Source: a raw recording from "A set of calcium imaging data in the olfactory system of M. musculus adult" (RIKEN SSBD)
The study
Two-photon GCaMP imaging in living adult mice of sensory neurons, their axon terminals in olfactory bulb glomeruli, and mitral/tufted cells, comparing activity during nasal airflow and odors at several dilutions.

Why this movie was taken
It is one of a series pairing benzaldehyde or valeraldehyde with periodic or continuous airflow. This trial is labelled benzaldehyde 1:100, periodic airflow (about one artificial sniff per 0.6 s); odor, dilution and airflow are inferred from file labels, the sniff interval partly from the series' signals. The cells are mitral/tufted, probably dendrites in glomeruli (inferred). Both panels show the same 509 x 24 µm strip, 0.66 µm per pixel. Top: GCaMP fluorescence (gray). Bottom: change from the 47-52 s mean; black none, red +30%, yellow +80%, white +150% or more, blue -25%, cyan -50%. There are 207 frames, 0.106 s apart, each the mean of 3 scans, covering 47.0-68.8 s of a 76 s recording. Stimulus times are not recorded; odor onset near 54 s is inferred from other trials' signals. The lower panel is blurred (4 µm), detector offset is not subtracted, and motion and bleaching are uncorrected. Nobody chose this recording for what it shows.

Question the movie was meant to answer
Does mitral/tufted activity along the strip change with airflow and odor, and if so where, when and in which direction?

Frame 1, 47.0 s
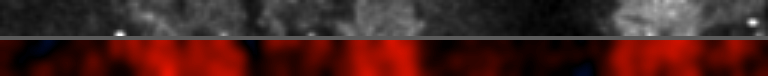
Mitral and tufted cells are the olfactory bulb's output neurons, and this strip probably cuts through their apical dendrite tufts. Each brighter, finely textured GCaMP patch is probably one glomerulus, where the tufts receive glutamate from sensory axons that share one odorant receptor; the dim gaps would be the tissue between glomeruli. Depolarization and spikes let calcium into the dendrites, so GCaMP reports excitation, smoothed by slow sensor decay. In other work, airflow alone can drive this pathway, because olfactory sensory neurons respond to pressure as well as odorants [PMC8007577], while periglomerular and granule cells inhibit the output neurons. The experiment asks how benzaldehyde changes activity that already follows an artificial sniff about every 0.6 s.

The odor is inferred to be still seconds away, yet the tufts are already active. Calcium stands roughly 20% above the 47-52 s mean in three main patches, while the tissue between them stays nearer its mean. Because that mean includes this moment, the rise suggests a peak within a fluctuating baseline, probably a shared sniff-driven volley. Spontaneous bursting or a slow decline from earlier activity could look the same in one frame; repeated rises at the sniff interval would favor airflow.

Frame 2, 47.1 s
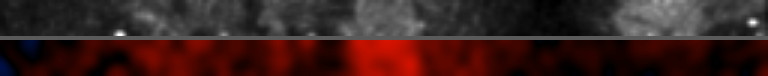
The three probable glomeruli are now falling out of step. Calcium in the two outer patches of tufts drops within 0.1 s, from about 20% above the mean to 4% in one and 10% in the other, while the tufts of the middle patch hold near their earlier level. Output neurons in the outer glomeruli have probably stopped firing, so that calcium is being pumped out and buffered. A drop this quick is plausible for a fast GCaMP if their resting level lies below the 47-52 s mean, and it argues against a slow decline left over from earlier activity there.

The middle tufts are probably still being driven, either by later or longer sensory input or by weaker local inhibition. In other work, mitral and tufted cells lock to the sniff at different times, tufted cells within a narrow window and mitral cells across a wider one [PMC7378796]. Small bright points in the tissue keep their positions, so sideways motion is unlikely, but a focus shift remains possible. If the earlier rise was a shared volley, its decay is not shared; one interval cannot yet show a sniff rhythm.

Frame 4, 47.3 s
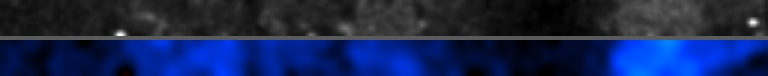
The output-neuron tufts are now between bursts of excitation across all three probable glomeruli. In the outer patch beside the widest dim gap, calcium falls fastest and sinks furthest, to nearly 30% below the mean. The middle tufts reach their mean about 0.1 s later than the outer patches, then drop to about 17% below, close to the remaining patch. The middle glomerulus was therefore probably delayed rather than persistently driven, as different sniff-phase timing would predict.

Firing has probably paused while pumps and buffers clear dendritic calcium. Falling below the mean need not signify inhibition below rest, because that mean includes the peaks; fading sensory input would suffice, though periglomerular inhibition could hasten it. The patches dim one after another while the widest gap stays within about 4% of its mean, which makes a focus shift less likely. A renewed rise near 0.6 s after the first would support airflow as the driver.

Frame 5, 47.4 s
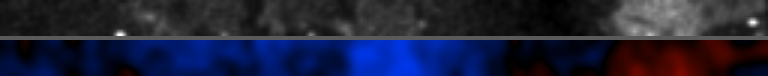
The output neurons of the glomerulus beside the widest dim gap have started a new burst of excitation. Calcium across their tufts jumps from nearly 30% below the mean to 5-10% above it in 0.1 s, while the neighbouring gap barely changes, so a focus shift is unlikely. Because the whole patch brightens almost together, its sensory axons are probably delivering a synchronous glutamate volley; in other work, electrical coupling and glutamate spillover among tufts sharing a glomerulus help synchronize them.

The middle tufts remain about 20% below the mean, and the far patch has recovered only partly. The glomerulus that fell fastest is thus the first to rise, and the middle one still lags, which supports different phases of a common rhythm. The rise begins about 0.4 s after the opening high, so a peak near 0.6 s would fit airflow, though intrinsic rhythmic bursting is not excluded.

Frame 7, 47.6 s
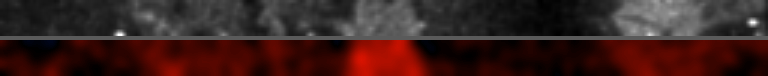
The output neurons have completed a second burst of excitation in the same order as the first. In the glomerulus beside the widest dim gap, calcium peaks first, near 25% above the mean, then falls to roughly 10% above by now. The far patch follows from below the mean to about 13% above and is also past its peak. The middle tufts start up last, after the far patch is already rising, and climb for longer, from about 20% below to 23% above, and are highest now.

This pattern, with the middle high and the outer patches falling, matches the one about 0.5 s ago, close to the inferred sniff interval. A shared rhythmic input, probably airflow-driven sensory volleys, is therefore more likely than independent spontaneous bursts, although two cycles cannot settle it. The middle delay is probably caused by later sensory drive or early periglomerular inhibition; calcium imaging of tufts alone cannot separate them.

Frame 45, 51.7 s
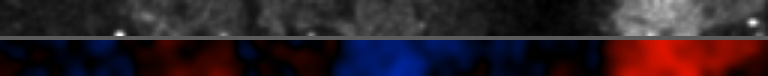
The output neurons are still in the same rhythmic state about 4 s on, with calcium cycling between roughly 20-25% below and 15-25% above the mean in the main patches. The tufts beside the widest gap again peak first, the far patch follows about 0.04 s later, and the middle tufts about 0.09 s after the first. The leading tufts have now fallen and risen again, about 0.6 s after their last peak, while the middle ones remain below the mean. A stable order and a 0.60 s period strengthen the case for airflow-timed sensory input over independent bursts, though no sniff record proves it.

Tissue bordering the middle glomerulus on its gap side pulses too, and peaks later still, about 0.13 s after the leading tufts, while the three main patches are falling. Its swings are weaker and vary between cycles; in the cycle just before this one they reach about 17% above the mean, and 25% at the border. It is probably a fainter, later-phase glomerulus. Before the inferred odor onset, no tufts show a sustained rise or suppression.

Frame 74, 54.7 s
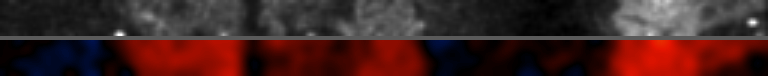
The output neurons are still following the sniff-like rhythm at about the inferred odor onset, with no sustained excitation or suppression yet. Over one cycle, calcium in the leading tufts beside the widest gap falls from about 25% above the mean to 30% below it, then recovers to 25% above after 0.6 s. Peaks and trough match those of earlier cycles. The tissue bordering the middle glomerulus again peaks last, which supports a distinct, later-phase group of tufts.

The middle tufts have just risen from about 20% below the mean to 15% above in 0.1 s, nearly joining the other patches. That near-coincidence does not mean their drive is arriving earlier: the imaging interval samples each sniff at a slightly different phase, and across these cycles the middle tufts keep peaking about 0.09 s after the leading ones. In other work, odor shifts the sniff phase of mitral cells, but no such shift is present here. Whatever sets the order of the glomeruli, whether sensory timing or local inhibition, is still unchanged, so benzaldehyde has probably not yet reached these circuits.

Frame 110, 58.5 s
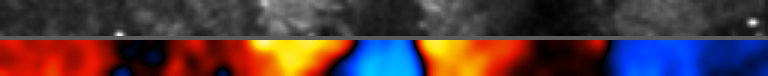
Benzaldehyde has probably reached the circuit: the output neurons have left their shared rhythm for a glomerulus-specific response that began at 55.2 s. Tufts of the middle patch and of the dim, weakly pulsing tissue between it and the far patch were excited together, out of their usual turn, within 0.1 s. The middle patch peaked near 57% above its mean at once; its neighbour averaged about 110%, with hot spots near 150%. The middle excitation then collapsed. Calcium crossed its mean at 56.1 s, was 30% below by 57 s, and is now about 40% below with its rhythm gone. These tufts were thus driven first and silenced afterwards, probably by inhibition recruited in the glomerulus or by sensory axons that ceased to transmit; imaging tufts cannot separate these.

The later-phase tufts took no part in the first burst, rising only from about 56.2 s; they now pulse between 45 and 70% above the mean. Their delay suggests slower input or mitral rather than tufted cells, which in other work start 0.5-2 s after odor onset [PMC4219419]. The first-excited neighbour has eased to 45-75% and still ripples with each sniff. The leading tufts sank from the start and now peak about 8% below the mean, when that neighbour dips. The far tufts pulse around their mean, and the dim tissue beyond them, up about 50% at 55.6 s, is 10-25% above. Sharp, opposite neighbours argue against focus drift or bleaching.

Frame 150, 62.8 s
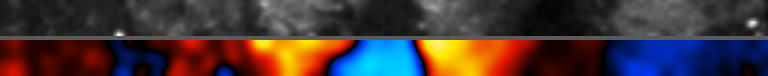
The odor response changed state abruptly at 61.2-61.4 s, about 6 s after it began, probably because odor delivery ended. Until then the pattern was steady. Within one sniff cycle the leading tufts beside the widest gap regained most of their airflow-driven excitation: peaks went from about 8% below the mean to 15% above, with troughs now near 27% below. So fast a recovery rules out bleaching as the cause of their loss and suggests that odor-bound inhibition was lifted, or that their sensory input was freed.

Other tufts switched at the same moment. Part of the far patch now pulses up to 25-35% above the mean. The later-phase tufts jumped from an average near 54% to about 74% above, while their ripple shrank from about 25 to 9 percentage points. The excited group between the far and middle patches also lost over half its ripple and has eased to 40-50%. The dim tissue beyond the far patch has lost its steady elevation and rises only briefly after the leading tufts peak. The strong ripple in the excited groups was therefore probably carried by odor arriving with each sniff.

The silenced middle patch ignored the switch and stays about 44% below the mean without a rhythm. Its suppression, and the excitation beside it, thus probably outlast odor delivery, kept up by residual benzaldehyde or by slow network after-effects.

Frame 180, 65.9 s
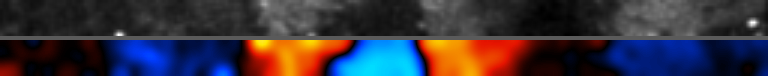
The odor response is fading slowly where tufts are excited but not where they are silenced. Over a full sniff cycle, the later-phase tufts now stay about 50-63% above the mean, down from 65-80%, and the excited group between the far and middle patches has eased to roughly 28-45%. If odor delivery has ended, clearing of residual benzaldehyde, decay of network activity or growing inhibition could each cause this; bleaching alone is unlikely, since the leading tufts have barely dimmed.

The silenced middle tufts remain about 45% below, with no measurable sniff ripple. Their suppression therefore does not simply track the excitation beside them, although saturated inhibition, lost sensory input or calcium already at its lowest level could hide such a link.

Elsewhere the sniff rhythm persists. The leading tufts swing from 29% below to about 15% above, and most of the far tufts follow about 0.1 s later, more than twice their lag before odor. Part of the far patch stays at or below the mean even at its peak, so its recovery is uneven.

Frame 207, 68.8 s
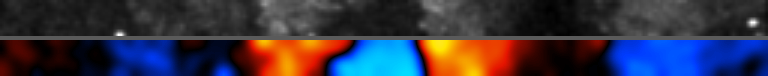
The output neurons end the movie still in the odor-changed state, with excitation fading slowly and suppression holding. Over the last sniff cycle, the later-phase tufts stay about 45-60% above the mean, and the excited group between the far and middle patches about 20-40%, both slightly lower than before. The silenced middle tufts remain about 45% below, with no airflow rhythm, some 13.5 s after the response began and about 7.5 s after the probable end of odor delivery.

Airflow still times the rest. The leading tufts jump from about 30% below to near the mean in 0.1 s, peak at about 13% above, then fall back. Part of the far patch peaks about 0.1 s later, 12% above, while its neighbour stays 5-20% below, so their recovery is truly split. Both excited groups dip around these peaks; later sensory drive or inhibition from neighbouring circuits could explain that.

Benzaldehyde thus probably adds excitation or suppression by glomerulus instead of scaling the sniff response uniformly. These states probably outlast odor delivery, though whether odorant lingers in the nose is unknown.

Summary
Mitral and tufted cells receive glutamate from sensory axons in the glomeruli and are restrained by local inhibitory neurons; GCaMP reports the calcium that follows their excitation. From 47 to 55.1 s, the probable glomeruli pulse every 0.60 s in a fixed order: the tufts beside the widest gap, the far patch 0.04 s later, the middle patch at 0.09 s, then the later-phase tufts bordering it at 0.13 s. Airflow-driven sensory volleys probably set this rhythm; a continuous-airflow trial of the same strip lacks it before odor.

At 55.2 s the middle patch and the weakly pulsing tissue between it and the far patch are excited together, to about 57% and 110% above their means. The middle patch then reverses: it crosses its mean at 56.1 s and settles near 45% below, without rhythm. The later-phase tufts rise only from about 56.2 s. The leading tufts keep weakened pulses below their mean. At 61.2-61.4 s the system switches within one sniff: the leading tufts and part of the far patch regain their pulses, the later-phase tufts step up, and the ripple in both excited groups shrinks. By 68.8 s excitation has eased while suppression holds.

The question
The movie largely answers it. Activity changes with a sniff-like rhythm at 47.0-55.1 s: patch calcium swings about 15-25% above and 20-30% below its mean, out of step. From 55.2 s it changes in both directions: lastingly up in the two groups flanking the middle patch, up for about 1 s and then down in the middle patch, down in the leading tufts until 61.2 s. Opposite signs with sharp borders argue against bleaching or focus drift. A second benzaldehyde trial repeats the sequence, switch included, while valeraldehyde gives a different map that largely collapses about 6 s after it starts, so the pattern is odor-specific. Odor delivery here probably ended near 61.2 s, but stimulus times are unrecorded. Detector offset is not subtracted, so percentages understate true changes, most in dim tissue.

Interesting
1. The same middle tufts are first excited, then silenced. Benzaldehyde evidently reaches their circuit, so a simple absence of input is unlikely; inhibition recruited by the burst or failing sensory axons could stop them. In other work, blocking glutamate receptors abolishes such suppression whereas blocking GABA-B receptors does not, which favors feedforward inhibition [PMC8578712]. The sequence is clear here, its cause uncertain. Imaging sensory terminals in this glomerulus, then blocking GABA-A receptors locally, would separate these.

2. Suppression and excitation both persist for at least 7 s after the 61.2 s switch, whereas responses to valeraldehyde mostly fade within about 1-2 s of its probable end. Benzaldehyde may linger in the nose, or the network may hold the state. The silenced calcium may also sit at its floor: with continuous airflow it falls only about 24%, from a lower starting level, to a similar raw brightness. I am moderately sure of the persistence. Recorded odor offset, photoionization measurement and voltage imaging would test it.

3. The later-phase tufts miss the first second of the response, reach a plateau near 55% above their mean by about 58.3 s, then jump to about 72% when the leading tufts recover. The jump suggests that odor-bound inhibition had been capping them, or that odor-timed drive gave way to steadier drive. The timing is clear, its origin unknown. Varying odor duration while imaging sensory terminals would show whether the jump follows odor offset.

